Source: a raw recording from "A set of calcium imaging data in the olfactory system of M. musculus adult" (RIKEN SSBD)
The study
The authors use in vivo two-photon calcium imaging at several levels of the adult mouse olfactory system to compare activity during nasal airflow and during odors at several dilutions.

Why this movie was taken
It is one trial of a concentration series that also includes a blank, other Hex dilutions and butyric acid. The mouse is tracheotomized, with artificial sniffing (inferred, one cycle per 0.6 s). GCaMP3 (brighter when calcium rises) reports mitral/tufted cells, inferred to be their dendrites in glomeruli. The odor is 'Hex' (hexanoic acid or hexanal) 1:8100, read from the file label. Stimulus times are not recorded; onset at about 55 s is inferred from sampled trials of the series. Both panels show the same 509 x 24 µm strip, 0.66 µm per displayed pixel. Top: fluorescence in gray. Bottom: dF/F against the mean of 48-53 s (black no change, red +30%, yellow +80%, white +150% or more, blue -25%, cyan -50%), blurred, detector offset not subtracted. 207 frames, 0.106 s apart, each the mean of 3 scans, cover 48.0-69.8 s of a 73 s recording. No motion or bleaching correction, so tissue shifts can look like signal changes.

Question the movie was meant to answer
Does fluorescence in this strip change around the inferred odor time or with the sniff cycle at this dilution, and if so where, when and in which direction?

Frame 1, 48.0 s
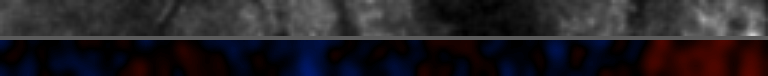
The strip most likely crosses several olfactory bulb glomeruli, where mitral and tufted cells spread their apical dendritic tufts to receive glutamate from olfactory sensory axons. In the mouse, each glomerulus collects axons from neurons expressing one odorant receptor, so neighbours can respond differently to the same odor. Depolarized tufts admit calcium and GCaMP3 brightens, while periglomerular and short-axon cells can inhibit both axons and tufts. Other work shows that many sensory neurons also sense airflow pressure, so the artificial sniff could drive the tufts every 0.6 s without odor. The trial asks whether dilute Hex adds to, suppresses or leaves unchanged that drive.

About 7 s before the inferred odor onset, the bulb is in its airflow-only state. Patches of labelled neuropil are separated by a wide dark gap and narrow dark lines, probably sparsely labelled tissue and blood vessels. The brightest patch, at one end of the strip, lies modestly above its own 48-53 s mean across nearly its whole width, whereas the other patches show only weak, mixed deviations. That coherence could mean a sniff-driven or spontaneous calcium rise confined to one glomerulus, but tissue shift could mimic it, and one frame cannot reveal a rhythm.

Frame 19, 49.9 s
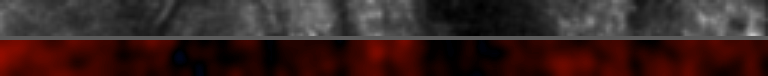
The tufts in the brightest patch, at one end of the strip, now look rhythmically modulated. Their GCaMP3 signal swings from about 8% below to 7-10% above its mean every 0.6 s, for roughly three cycles, which matches the artificial sniff. This strengthens the idea that airflow alone drives this glomerulus, probably through pressure-sensitive sensory axons releasing glutamate each cycle. GCaMP3's slow decay would blunt such calcium pulses, consistent with swings this small.

The drive reaches other glomeruli too. Around 49.3 s and again at 49.9 s, the patches flanking the dark gap brighten together with this one and dip between. The neuropil at the opposite end peaks about 0.1 s later, near 49.4 and 49.9-50.0 s, and returns to its mean at 49.7 s, so it follows the same rhythm with shallower dips. Because the trachea is opened, the animal's own breathing need not keep the nasal rhythm, which makes breathing movement a less likely source. No odor is expected yet, so this is the baseline any Hex response must exceed.

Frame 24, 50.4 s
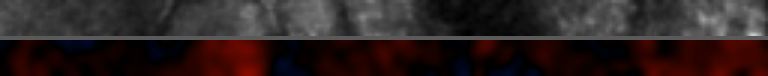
The tufts complete another sniff cycle, but the glomeruli do not reach the same phase together. In the brightest patch, GCaMP3 falls about 8% below its mean by 50.1-50.2 s and is above it again by 50.4 s. The patch across the gap-side border bottoms later, around 50.2-50.3 s. On the far side of the dark gap, one patch is still elevated at 50.1 s and dips only at 50.3 s, while its neighbour rises abruptly by about 9% at 50.4 s with a sharp edge between them. The opposite end declines from 50.0 s and also bottoms only at 50.3 s, so it dips with the others but about 0.1 s behind the brightest patch.

Such lags argue against a shared illumination change. They probably reflect different sensory-axon latencies or local inhibition; in other work, mitral and tufted cells lock to different sniff phases (PMC7378796). The swings are small, but the tissue keeps its lateral position to within about 0.3 µm, far less than the width of a patch, so sideways movement contributes little; a change in depth is harder to exclude.

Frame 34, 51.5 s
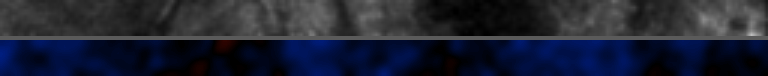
The mitral and tufted tufts stay in the airflow-only state, and the brightest glomerulus keeps its rhythm: its GCaMP3 signal is high at 50.4 s, low at 50.8 s, high again at 51.0-51.1 s and low by 51.3-51.4 s. Two peaks about 0.6 s apart fit continued sniff drive through sensory axons.

The neuropil that rose abruptly at 50.4 s fades to about its mean by 50.8 s and shows no comparable rise around 51.0-51.2 s. A single spontaneous burst, or one unusually effective sniff, is therefore likelier than a regular latency. Its sharp-edged neighbour peaks later, near 50.6 s, and is weakly raised again at 51.1-51.2 s, so it may follow the sniff with a lag.

By 51.5 s most neuropil has sunk below its mean, but the brightest patch, which bottomed at 51.4 s, is already recovering. Uniform dimming is therefore unlikely; probably several glomeruli share a between-sniff trough that the brightest one leaves first.

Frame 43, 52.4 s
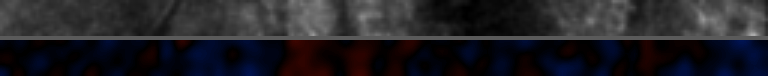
The bulb is still in its airflow-only state, and the tufts of the brightest glomerulus keep step with the sniff. Its GCaMP3 signal peaks again near 51.6 and 52.2 s, making four successive peaks about 0.6 s apart since 50.4 s.

The two patches beyond the dark gap, on either side of a narrow dark line, peak at 51.7-51.8 s and again at 52.3 s, one frame after the brightest glomerulus. By 52.4 s they too are fading, while the brightest has dropped below its mean. This repeat supports the earlier suggestion of a sniff-locked lag of about 0.1 s, probably set by slower sensory-axon drive or local inhibition. Nearly all neuropil shares a trough at 52.0 s, while the opposite end stays mostly low without a clear peak.

The brightest patch falls from its peak to near its mean within about 0.2 s, and its fine texture fades with it, as expected if the calcium signal is carried mainly by the brighter processes. The patches do not visibly shift sideways, so the rhythm probably reports calcium, although a small change in depth could add to it.

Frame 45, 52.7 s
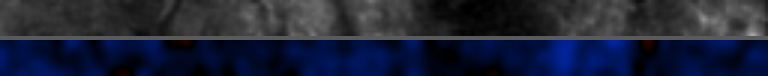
The bulb enters another between-sniff trough, still on airflow alone about 2 s before the inferred odor onset. Nearly all the tuft neuropil falls below its mean at 52.6 s and stays low at 52.7 s, about 0.6 s after the shared trough at 52.0 s, as expected if sensory-axon drive lapses once per sniff. The brightest glomerulus is lowest at 52.6 s and already partly recovering at 52.7 s, when its gap-side neighbour is at its deepest, so that neighbour again bottoms later.

The two patches beyond the dark gap drop from slightly above to below their means within 0.1-0.2 s, a step of only about 6%. A fall this small could be calcium clearing from the last sniff, because their resting level already includes sniff-driven signal that can decay. The dark line between them holds its position to within about 0.3 µm, so sideways movement is not the cause, though a small depth change remains possible. The trough repeats at the sniff period, so its depth should not be read as odor-related inhibition.

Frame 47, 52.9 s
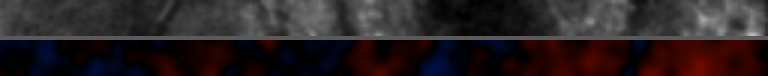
The tufts enter the next sniff cycle, and the glomeruli rejoin in sequence. In the brightest glomerulus, GCaMP3 climbs from below to above its mean at 52.8 s and stays up at 52.9 s, about 0.6 s after its 52.2 s peak, as expected if airflow is driving its sensory axons again. The rise stops at the dark border with the gap-side neighbour, which is still slightly low at 52.8 s and crosses above its mean only at 52.9 s. That repeats its lag of about 0.1 s and fits separate glomerular inputs better than uniform brightening.

Beyond the dark gap, the nearer patch also rises at 52.9 s, while its partner across the narrow dark line is only climbing back to its mean. The partner therefore probably trails the nearer patch slightly, which fits a separate sensory input. The opposite end returns only to about its mean. Odor is not yet expected.

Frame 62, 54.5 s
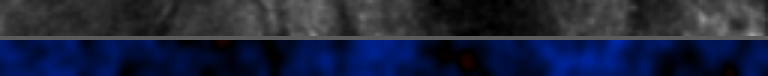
The tufts remain on airflow alone, about half a second before the inferred odor onset. The brightest glomerulus still follows the sniff: GCaMP3 drops below its mean at 53.1 s, recovers at 53.4 s and falls again at 53.7 s. Its gap-side neighbour stays raised at 53.1 s and is deepest at 53.8-53.9 s, when the brightest glomerulus is already returning to its mean, so the lag persists.

At 54.1 s one patch beyond the dark gap, across the narrow dark line from the nearer patch, rises by about 9% on average and about 14% along one edge, while the others gain only a few percent. It is below its mean by 54.5 s. The rise follows the small peak of the brightest glomerulus by about 0.1 s and resembles this patch's own sniff peak at 52.3 s, so it is probably one comparatively effective sniff rather than a spontaneous burst.

Most neuropil is low at 53.7, 53.9 and 54.5 s, with only a partial rebound at 54.1 s. Sensory drive may be weakening slightly, but bleaching or a depth shift could also lower it, and this should not be read as odor-evoked inhibition.

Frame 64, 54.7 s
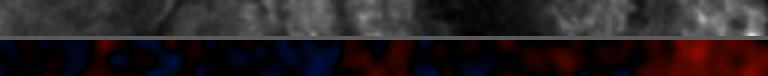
The tufts begin the next airflow cycle, and the brightest glomerulus leads again. Its GCaMP3 signal jumps from slightly below its mean at 54.5 s to clearly above it at 54.6 s, and is still higher at 54.7 s. This falls about three sniff periods after the 52.8 s rise, so the beat is kept. The size, probably 10-20%, is near that of earlier swings, so the rise needs no odor to explain it.

The gap-side neighbour is still low at 54.6 s, with a sharp boundary between the two, and only recovers to its mean or just above at 54.7 s. The nearer patch beyond the dark gap does the same, while its partner across the narrow dark line stays slightly low. These repeated lags fit separate sensory-axon inputs, though breathing-linked movement could add to them.

The opposite end also returns to about its mean. Such a quick, widespread recovery weakens my suggestion of bleaching or fading sensory drive; the preceding low was probably largely a deep between-sniff trough or a brief depth shift.

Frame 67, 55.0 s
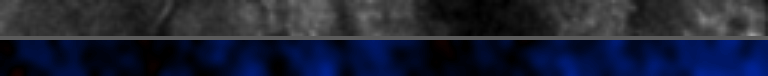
The tufts finish one airflow cycle and enter the next trough, just as the odor is inferred to start. The brightest glomerulus peaks first, at 54.7 s. Its GCaMP3 signal is already fading at 54.8 s, when its gap-side neighbour, the nearer patch beyond the dark gap and the opposite end reach their highest. The opposite end fades last, still partly raised at 54.9 s, so it probably also follows the sniff, but late and weakly. The partner across the narrow dark line stays near or below its mean, as if this sniff barely drove it.

By 55.0 s almost all neuropil is low, deepest in the brightest glomerulus at perhaps 10-15% below its mean. That lies four sniff periods after its 52.6 s trough and resembles earlier ones, so it is probably the usual lapse in sensory drive, with some movement, rather than Hex-evoked inhibition. No odor response is visible yet; the coming sniffs are the first real test.

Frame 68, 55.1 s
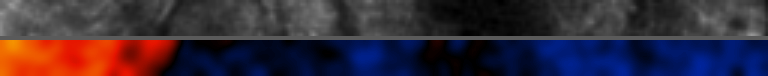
The tufts at the end opposite the brightest glomerulus are suddenly strongly excited. Their GCaMP3 signal jumps from near or slightly below its mean to about 30-60% above it within one 0.1 s step, several times larger than this neuropil's sniff-linked swings so far. The rise fills the patch and stops at the slanting dark, vessel-like line, as expected if sensory axons of one receptor type release glutamate into a single glomerulus.

This end usually followed the sniff late and weakly, but it now fires while the other patches remain in their trough. Together with the inferred onset at about 55 s, this makes it the first good candidate for a Hex response. An unusually strong spontaneous burst is still possible until later sniffs show whether it persists. The dark line and local texture shift slightly, so movement may add to the signal, but hardly explains a rise across the whole patch. The other glomeruli stay near or below their means, giving no clear sign of either excitation or odor-evoked inhibition.

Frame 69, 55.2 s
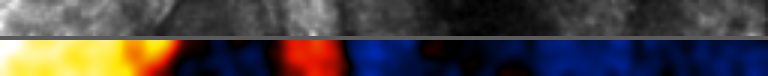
The odor-candidate response is growing and now involves a second glomerulus. In the end glomerulus opposite the brightest one, GCaMP3 climbs within 0.1 s from about 40% to about 110% above its mean. Its tufts are therefore still admitting calcium, most at the outer edge and less beside the slanting vessel-like line. A doubling is far beyond earlier sniff swings and too large for movement alone.

The partner patch across the narrow dark line from the nearer patch joins one frame later, jumping from near its mean to about 30% above it between sharp borders, already well beyond its pre-odor sniff peaks of up to 12%. The neuropil lying between the two responders stays near or slightly below its mean, so activity is not simply spreading sideways. Two receptor inputs with different latencies or sensitivities to Hex would fit.

The other glomeruli do not take part in this sniff as usual. The brightest glomerulus, which stood 9% above its mean one sniff period earlier at 54.6 s, is still about 8% below it, and the nearer patch and the gap-side neighbour are about 11% low, deeper than at that phase. Early inhibition is possible, but a single late beat could look the same.

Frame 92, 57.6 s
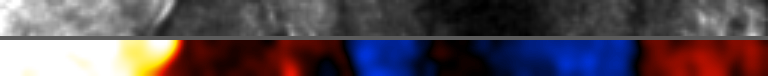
The tufts in the end glomerulus opposite the brightest one now hold a sustained response, as expected if its sensory axons are driven again with each odor-laden sniff. Their GCaMP3 signal reaches at least 150% above its mean by 55.4 s and stays near that level, with sniff-locked dips at 56.8 and 57.4 s. This persistence makes Hex much likelier than a spontaneous burst.

The partner patch responds transiently: about 115% at 55.5 s and 105% at 56.0 s, then smaller sniff humps of about 50% at 56.7 s and 30% at 57.2 s, and near its mean by 57.6 s. Each sniff drives it less, perhaps through receptor adaptation or feedback inhibition. The neuropil between them rises only to about 17% at 56.1 s and sinks again while the end glomerulus is still near its maximum, so weak drive of its own is likelier than light spread.

The nearer patch and the gap-side neighbour sink 10-18% below their means and lose most of their sniff rhythm, with swings shrinking from 13-15% to about 2-5%. Losing the beat while the brightest glomerulus still swings points to suppressed drive, probably lateral inhibition, rather than a depth shift. The brightest glomerulus itself misses the beat due near 55.3 s, sinking about 15% by 55.5 s, and peaks only weakly at 55.8 s. Its swings then grow, reaching 16-17% above its mean at 57.0 and 57.6 s, against 3-10% before odor. Brief inhibition followed by stronger drive would fit, though a change in airflow with odor switching could also enlarge the swings.

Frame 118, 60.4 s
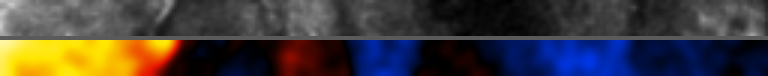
The tufts in the odor-responding end glomerulus are still excited, but less so with successive sniffs. Their GCaMP3 peaks decline from about 148% above the mean at 57.6 s to 140% at 58.9 s and 129% at 60.1 s, while the lows between sniffs fall faster, from about 114% at 57.9 s to 79% at 60.4 s. The rebound after every low shows that sensory axons still drive the tufts each sniff, with receptor adaptation or feedback inhibition weakening the effect. Falling odor concentration would look similar.

The brightest glomerulus keeps the sniff beat with enlarged swings: it rises 14-17% above its mean at each peak and falls slightly below it between, about 20% in all against 16% before odor. Its average is therefore raised, either because Hex adds weak drive or because airflow changed with the odor line. Meanwhile the nearer patch stays 10-15% low and the gap-side neighbour 12-19% low at every phase, almost without a sniff rhythm. That supports lateral inhibition; bleaching or a depth shift would not remove the beat only there. The partner patch is no longer strongly driven but still shows weak sniff peaks of about 8-10% at 59.0, 59.6 and 60.3 s, and the neuropil between it and the end glomerulus rises briefly by about 12% at 58.8-58.9 s.

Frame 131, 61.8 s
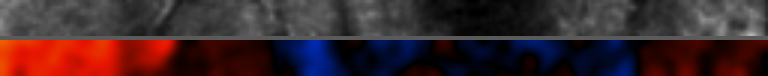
The end glomerulus now appears to be losing its odor drive. Its tufts still follow the sniff at first: GCaMP3 rebounds to about 100-120% above its mean at 60.6 s, eases by 61.1 s and recovers to roughly 90% at 61.3 s. It then falls to 50-60% at 61.5 s and 35-40% at 61.8 s, two sniff periods after the 60.6 s rebound. The brightest glomerulus is weakly raised at 61.8 s, so airflow probably continues. Hex has therefore probably ended or been greatly diluted, leaving calcium to clear; the fall is plausible for GCaMP3 decay.

Meanwhile the nearer patch and the gap-side neighbour, 10-15% low through 61.1 s, partly recover at 61.3 s, dip again and are close to their means by 61.8 s. If this holds, release from lateral inhibition fits better than bleaching or a lasting depth shift, which I had left open. The partner patch dips about 10% at 61.8 s, perhaps only its late sniff trough.

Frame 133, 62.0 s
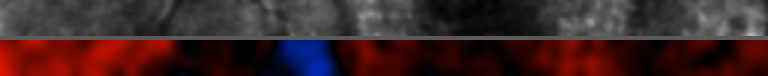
The bulb is returning to airflow-only activity, as if this sniff carries air but little Hex. The end glomerulus keeps losing calcium: its GCaMP3 signal falls from about 35-40% to roughly 15-25% above its mean in 0.2 s. It shows no rebound yet, although its sniff response often comes late.

The nearer patch and the gap-side neighbour, slightly low at 61.8 s, cross their means at 61.9 s and stand perhaps 10-15% above them by 62.0 s. The brightest glomerulus, already raised at 61.8 s, is fading by then, so the pre-odor order of sniff responses has returned. Recovery of both patches as the end glomerulus quiets supports release from lateral inhibition, though movement could add to so quick a rise.

The partner patch alone stays low, about 15-20% below its mean between sharp borders. Inhibition outlasting its odor response is possible, but a late sniff trough, which I suggested earlier, is not excluded after only 0.2 s.

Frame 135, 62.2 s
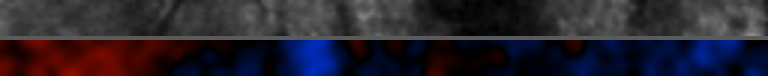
The bulb enters an ordinary between-sniff trough, with the glomeruli quieting in their pre-odor order. The brightest glomerulus goes first: its GCaMP3 signal slips below its mean at 62.1 s and is roughly 10% low by 62.2 s. The nearer patch and the gap-side neighbour are still weakly raised at 62.1 s and fall to or just below their means one frame later. This comes 12 sniff periods after the 55.0 s trough, so it is probably a lapse in airflow drive, with some movement, rather than returning suppression; their next peak will test that.

The end glomerulus only slides from about 15-25% to 10-15% above its mean, without a late rebound, as expected if its calcium is clearing with little Hex left.

The partner patch stays 15-20% low between sharp borders. It has now been low since 61.8 s, about two-thirds of a cycle, while its neighbours rose and fell. A simple late trough is therefore less likely, and lingering inhibition or weakened axon input more likely, though a full cycle is still needed.

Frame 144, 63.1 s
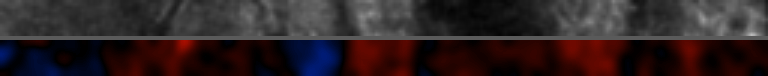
The bulb is back under airflow drive, except that the partner patch remains suppressed. The brightest glomerulus rises by 62.4 s and fades by 62.6 s, while the nearer patch and the gap-side neighbour peak at about 62.5 s, 12-13% above their means, and fade later. All three are low at 62.8 s and raised again at 63.0 s. These rebounds, one sniff apart, pass the test I set and show that the odor-period suppression has lifted.

The partner patch stays about 12-18% low with little rhythm until 62.9 s, now for two sniff cycles, so a late trough is ruled out. It eases to about 8-10% low at 63.0-63.1 s as its neighbours peak, the first hint that its drive is returning. Lingering inhibition or weakened axon release after its odor response is likelier. Loss of the airflow-driven activity included in its baseline could also contribute.

In the end glomerulus, GCaMP3 falls to its mean, then slightly below toward the outer edge by 63.0-63.1 s, so its odor-evoked calcium has essentially cleared, but no sniff rhythm has returned there. A thin structure along the far side of the slanting vessel-like line brightens from about 62.4 s. The line and the process on its other side do not move, so displacement is not evident.

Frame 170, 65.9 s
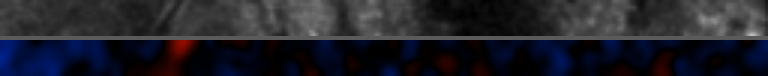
The partner glomerulus now escapes its post-odor suppression and rejoins the airflow rhythm. Its GCaMP3 signal, about 10% low at 63.2-63.4 s, touches its mean at 63.7-63.9 s and then peaks about 10% above it at 64.3 s and 14-15% above it at 64.9 and 65.6 s, while its lows rise from -12% to -1%. Both peaks and lows climb together, so sniff phase does not explain the change. Its tufts probably regain axon input as presynaptic inhibition or adaptation wears off, which makes permanently lost baseline firing less likely.

The end glomerulus has moved the other way. Its tufts settle about 3-6% below their mean, and about 10% at the outer edge, from 63.6 to 65.9 s, and their sniff swings, about 8% before odor, have almost vanished. Its strong response therefore leaves it less responsive to airflow, perhaps from receptor adaptation or lingering inhibition; bleaching alone would lower the level but not silence the beat. The thin structure beside the vessel stays bright.

Elsewhere the sniff continues: the brightest glomerulus is deepest at 64.5 s, while its gap-side neighbour is weakly raised. Its peaks now rise only 2-6% above the mean, while the nearer patch and the neighbour reach 8-14%.

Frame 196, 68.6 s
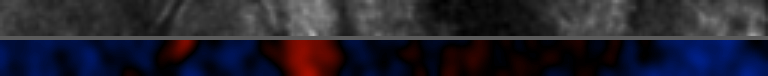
The partner glomerulus is now under renewed airflow drive. Its GCaMP3 signal peaks about 16% above its mean at 66.8 s, 20% at 67.4 s, 9% at 67.9 s and 18% at 68.5 s, one sniff apart, and returns to about its mean or just below at 67.7 and 68.2 s. This is a sniff rhythm rather than a slow wave, and its larger peaks exceed its pre-odor ones of 4-12%, as if recovery from inhibition or adaptation overshoots.

The nearer patch and the gap-side neighbour peak with each of these sniffs too, at 66.7, 67.3, 67.9 and 68.4-68.5 s. At 68.6 s they have already faded while the partner is still raised between sharp borders, which is its usual lag of up to 0.1 s rather than a missed sniff.

The end glomerulus stays about 5-9% low, deeper at the outer edge, with sniff swings of only about 2% and no second Hex response. The brightest glomerulus still beats every sniff, but its peaks now only reach about its mean and its troughs lie 9-14% below it. Its airflow drive or resting calcium therefore seems reduced.

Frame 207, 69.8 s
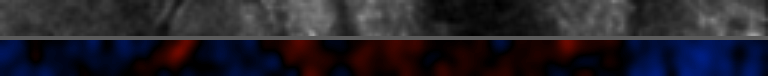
The bulb ends the movie on airflow alone, with sniff drive reaching most glomeruli again. Nearly all neuropil shares troughs at 68.7-68.8 and 69.4 s, one sniff apart. The partner, the nearer patch and the gap-side neighbour rise about 3-6% above their means at 69.1 s, and 2-5% again at 69.8 s, smaller peaks than before, so these sniffs seem less effective in all three.

The brightest glomerulus still leads: it recovers to about its mean at 69.6 s and is low again by 69.8 s, as the others rise. Its peak barely reaches its 48-53 s mean, suggesting a lower resting signal.

The end glomerulus stays about 3-7% low, without a second Hex response. It and the brightest glomerulus are the two that have sunk, while the nearer patch, the neighbour and the partner average at or above their means over the last few seconds. Uniform bleaching therefore does not explain the pattern. Reduced drive after the odor period fits better, although a local change in depth cannot be excluded.

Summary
Each glomerulus probably relays one receptor type's axon input to mitral and tufted dendrites, where GCaMP3 reports calcium. Before odor (48-55 s), airflow alone modulated the glomeruli by about 8-16% every 0.6 s. The brightest led, and the others lagged by about 0.1 s.

At 55.1 s the end glomerulus opposite the brightest was abruptly excited, reaching at least 150% above its mean by 55.4 s. It stayed active for about 6 s, beating with the sniff but weakening, probably through adaptation, feedback inhibition or falling odor concentration. It decayed from about 61.3 s to its mean by 63 s (time constant about 0.4 s), then stayed about 5% low and almost without a sniff rhythm. The partner glomerulus joined at 55.2 s, peaked near 115% at 55.5 s, and was near its mean by 57.6 s. It was 10-18% low at 61.7-63.1 s, then recovered and followed the sniff from about 64.3 s with larger peaks than before odor. The nearer patch and the gap-side neighbour were 10-19% low from about 55.1 to 61.2 s and lost most of their sniff rhythm, then regained sniff peaks from 62.0 s. The brightest glomerulus missed one beat near 55.3 s, swung more strongly from about 57 to 61 s, and ended with its sniff peaks barely reaching its baseline mean.

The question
The movie answers this clearly for excitation and, with the control trials, fairly well for suppression. Fluorescence rises strongly in the end glomerulus (55.1-62 s) and briefly in the partner (55.2-57.5 s). In the blank trial of the same strip the end glomerulus shows only its sniff rhythm and the partner rises to 36% at most, whereas Hex 1:900 repeats both large responses, so Hex is the likely cause although stimulus times are not recorded.

The nearer patch loses its rhythm and sinks in both Hex trials but not in the blank, so this suppression is likely odor-linked. The gap-side neighbour also sinks in both, but it partly sinks in the blank as well. The brightest glomerulus misses its first beat in both Hex trials only; its enlarged swings also occur in the blank, so they may reflect airflow or residual odor at valve switching rather than Hex. Sniff-period modulation is visible before, during and after odor. Sideways movement locked to it is below about 0.3 µm, and the rhythm vanishes selectively in some glomeruli, so it is mainly neural; depth changes are not measured.

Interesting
1. The partner responds briefly, falls below baseline and then overshoots, while the end glomerulus stays active and afterwards loses its sniff rhythm. The partner's sequence recurs at 1:900, but the end glomerulus's lasting loss of rhythm does not. Receptor sensitivity, adaptation or local inhibition may differ. I am confident of the time courses, not of the cause. Imaging axons and tufts separately, with and without GABA-B block, would test this.

2. Two patches lose their airflow drive while the end glomerulus is active and recover as it quiets, suggesting lateral inhibition. In other work, strong lateral inhibition is scarce and comes from only a handful of surrounding glomeruli (PMC6367436), so selective targets would fit. My confidence is moderate to high for the nearer patch and lower for the neighbour, which also dips in the blank. Imaging the sensory axons there, and silencing periglomerular or short-axon cells, would test it.

3. Glomeruli reach their airflow peaks in a repeatable order: the brightest first, the neighbour and nearer patch about 0.07 s later, and the partner and end glomerulus about 0.1 s later. A similar order before odor in the four other trials I compared raises my confidence to moderate, although the lags are about one frame. They may reflect sensory latencies or mixes of mitral and tufted cells, which lock to different sniff phases (PMC7378796). Faster imaging with recorded airflow and cell-type-specific labels would test it.

